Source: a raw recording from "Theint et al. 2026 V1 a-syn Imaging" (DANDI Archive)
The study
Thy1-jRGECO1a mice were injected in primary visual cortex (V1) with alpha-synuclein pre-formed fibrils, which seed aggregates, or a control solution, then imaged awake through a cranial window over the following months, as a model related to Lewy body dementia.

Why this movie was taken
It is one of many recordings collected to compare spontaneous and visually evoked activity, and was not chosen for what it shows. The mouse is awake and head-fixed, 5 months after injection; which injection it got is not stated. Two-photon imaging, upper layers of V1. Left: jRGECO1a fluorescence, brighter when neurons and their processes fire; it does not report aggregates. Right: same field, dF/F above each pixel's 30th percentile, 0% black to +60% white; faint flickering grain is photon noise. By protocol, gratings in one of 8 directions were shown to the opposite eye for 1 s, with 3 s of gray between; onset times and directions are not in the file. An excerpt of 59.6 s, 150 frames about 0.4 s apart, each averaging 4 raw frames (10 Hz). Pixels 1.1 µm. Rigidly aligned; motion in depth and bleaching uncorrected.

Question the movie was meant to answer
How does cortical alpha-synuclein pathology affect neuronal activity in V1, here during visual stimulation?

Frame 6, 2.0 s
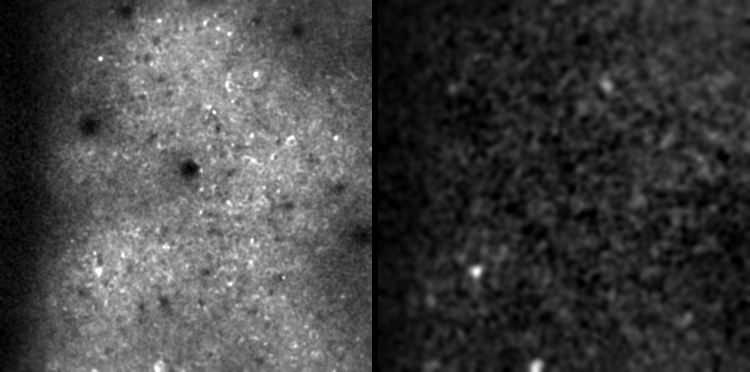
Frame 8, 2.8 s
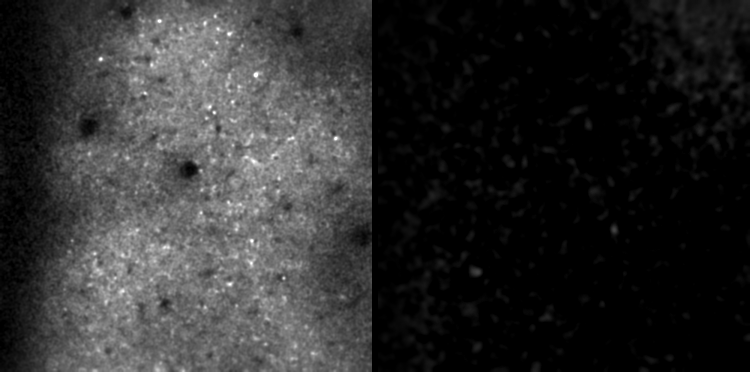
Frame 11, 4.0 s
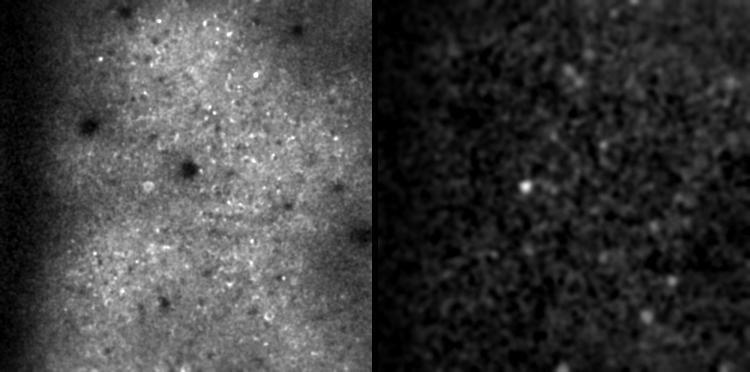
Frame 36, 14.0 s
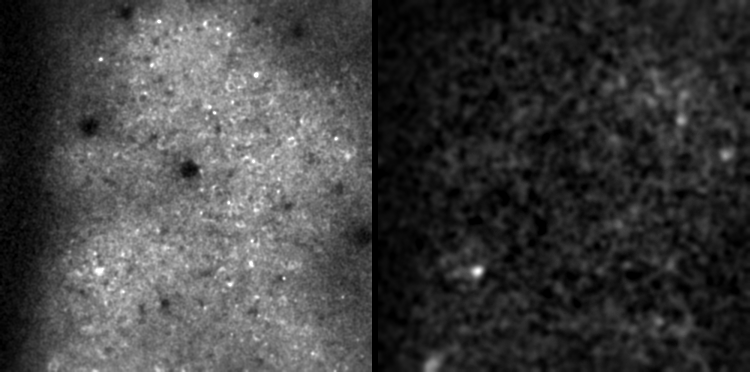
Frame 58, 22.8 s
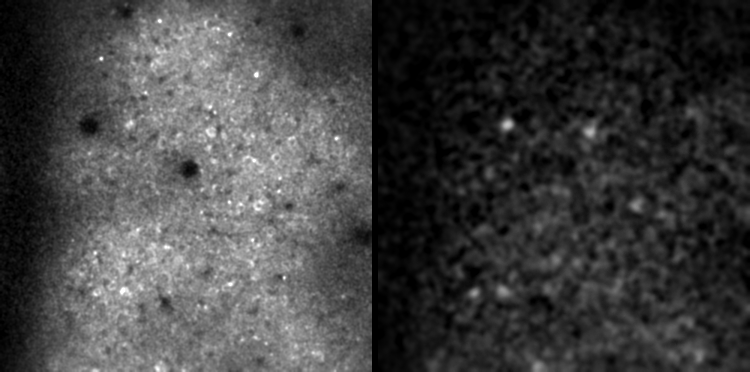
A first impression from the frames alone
The same scattered ensemble comes back on selected cycles. Seen: these four cells are raised together near 1.6-2.0, 22.0 and 34.0 s. On other cycles of the same phase the rhythmic neuron fires without the lower-edge burster (for example 14.0 and 54.0 s). The notes follow these cells mostly one by one. Inference: this fits a recurring assembly, either neurons sharing a preferred grating axis or a recurrently linked group released by a given brain state. Established: in mouse V1, cells with similar tuning can be spatially intermingled, so scatter does not argue against a common preference. Ensemble reliability may be a more sensitive readout of synaptic pathology than mean rate, but this recording cannot test that.

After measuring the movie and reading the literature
Four V1 neurons coincide; recurring ensemble not shown
Four scattered visual-cortex neurons really do brighten together on three of fifteen 4-second cycles, but one of them brightens on all fifteen and does not vary with the others, so this minute of recording does not show that the four form a group.

What cannot be tested comes first: grating directions, running and treatment are not in the file, so neither proposed cause, nor any link to synuclein, can be checked. The source paper could not be opened.

What is seen: the four named cells rise together on 3 of 15 cycles, by 0.15-0.64 dF/F against noise of 0.03-0.055. Only 1 of 300 random spots exceeds 0.10 on all three, and motion and focus are normal. Several rises are small: a 0.20 threshold keeps at most one of the cycles.

The field pulses every 4.0 s, matching the stated 1 s grating plus 3 s gray. The rhythmic neuron exceeds 0.15 on 15 of 15 cycles, so it would attend any coincidence of the others. It does not covary with them (r -0.14 to -0.32) and is weak on two of the three cycles. As a foursome the group ranks 1769 or 2900 of 8855, depending on which lower-field cell was meant. Recurring foursomes among 14 selective ROIs number 1 against 0.3 expected (p=0.23).

Against this reading, the other cells covary without the rhythmic one: edge burster, upper and lower cell have mean r 0.52 (uncorrected p=0.0004), and population regression does not remove it. Joint counts for all five candidates reach p=0.018-0.033. But these cells were chosen because they coincide. Among all trios of active ROIs this one ranks 19 of 1771, and after correcting for the choice p=0.80. The best foursome anywhere does beat chance (p=0.02), so some cells share variation, as co-tuned neurons would; the named four are not that group.

The burster leads the rhythmic cell by 0.8 s on 2 of the 3 cycles and bursts once off phase. The 54.0 s counterexample is a weak rise of the burster; 14.0 s is clean. Averaging four raw frames hides order below 0.4 s, and 15 excerpted cycles limit power after correction.

Elsewhere, 0 of 2 other grating movies show excess foursomes, while 1 of 3 dark movies does. This mouse's other fields could not be matched.

My inference, about 75%: an always-responding neuron coinciding with selective, variable ones. The nearest paper opened, PMC8376248, already describes V1 ensembles during gratings that beat shuffles; PMC4974656 finds diverse, weakly clustered tuning. Nothing established is left as new.

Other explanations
1. Shared grating preference among B, C and D2 without A (about 15% as main account; may coexist). For: C-D2 r .69, .56 without the three cycles; B-C .46, .45 without them; off-phase r only .15-.17. Against: selection-corrected p=.80; B fires early and off phase. Needs directions, which are absent.

2. Recurrently linked assembly released by a brain state (about 4%). For: B precedes A on 2 of 3 cycles; raw similarity of 77 held-out ROIs ranks these cycles 3 of 455 triples. Against: 33 of 455 with cells equalised; only 1 of 77 ROIs raised in all three; B-D1 r .74 falls to -.20 without the three cycles. Needs running or pupil data, absent.

3. Global gain, arousal or neuropil (about 5%). For: joint counts for A,B,C,D1 weaken as more neuropil is subtracted. Against: cells remain raised after subtraction; trio covariation survives population regression.

4. Motion, focus or processing artefact (about 1%). Against: checks. Rigid alignment is not a projection and cannot light four distant cells. Averaging 4 raw frames (0.4 s) hides any onset order below 0.4 s and can make near-coincidences look simultaneous. The excerpt holds 600 of 1500 raw frames, so 15 cycles limit the statistics. The 30th-percentile baseline and clipping change amplitude, not timing.

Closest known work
Nearest, PMC8376248 (passages opened): awake mouse V1 layer 2/3, two-photon, spontaneous and grating-evoked ensembles tested against shuffles. Same: coactive V1 cells during gratings. Differs: one direction shown 50 times per session, ensembles beat shuffles; here 15 unlabelled cycles and the named four do not. Nothing is left as established new; only this unlabelled example in a synuclein-study mouse.

PMC4974656 (passages opened): V1 tuning similarity falls with distance (about 40 µm) amid diverse tuning; consistent with scattered co-tuned cells, not a test of these.

PMC8643497 (passages opened): striatal fibril seeding raises pairwise correlation during whisking in somatosensory cortex; different area, site and measure.

PMC11015011 (not opened, abstract): V1 onsembles and offsembles. PMC4338011 (not opened, abstract): V1 activity patterns awake and under isoflurane.

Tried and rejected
Reliable four-cell ensemble: A responds on 15 of 15 cycles and does not covary; ranks 1769 and 2900 of 8855.

Trio without A: striking uncorrected, lost on correction for selection.

Population replay: 3 of 455 raw, 33 of 455 equalised; driven by ROIs near D1.

Fixed order of 8 directions: lag-8 similarity not clearly raised (.05 here; -.18 and -.04 in other grating movies), so no orientation could be assigned.

Looser foursome search without a cap on responsiveness: 62 against 35 expected, p=.05; p=.23 with the cap.

A check matched the wrong ROI for C; its four-cell tests were discarded. Checks used z-scores inflated by activity; at those thresholds the joint counts were 0-1 cycles (p .27-1.0). A check's roll test (p=.003, .007) goes against my reading; it scores the very frames used for selection, so it was down-weighted. The eigenvalue step in a check crashed and was redone in a check.

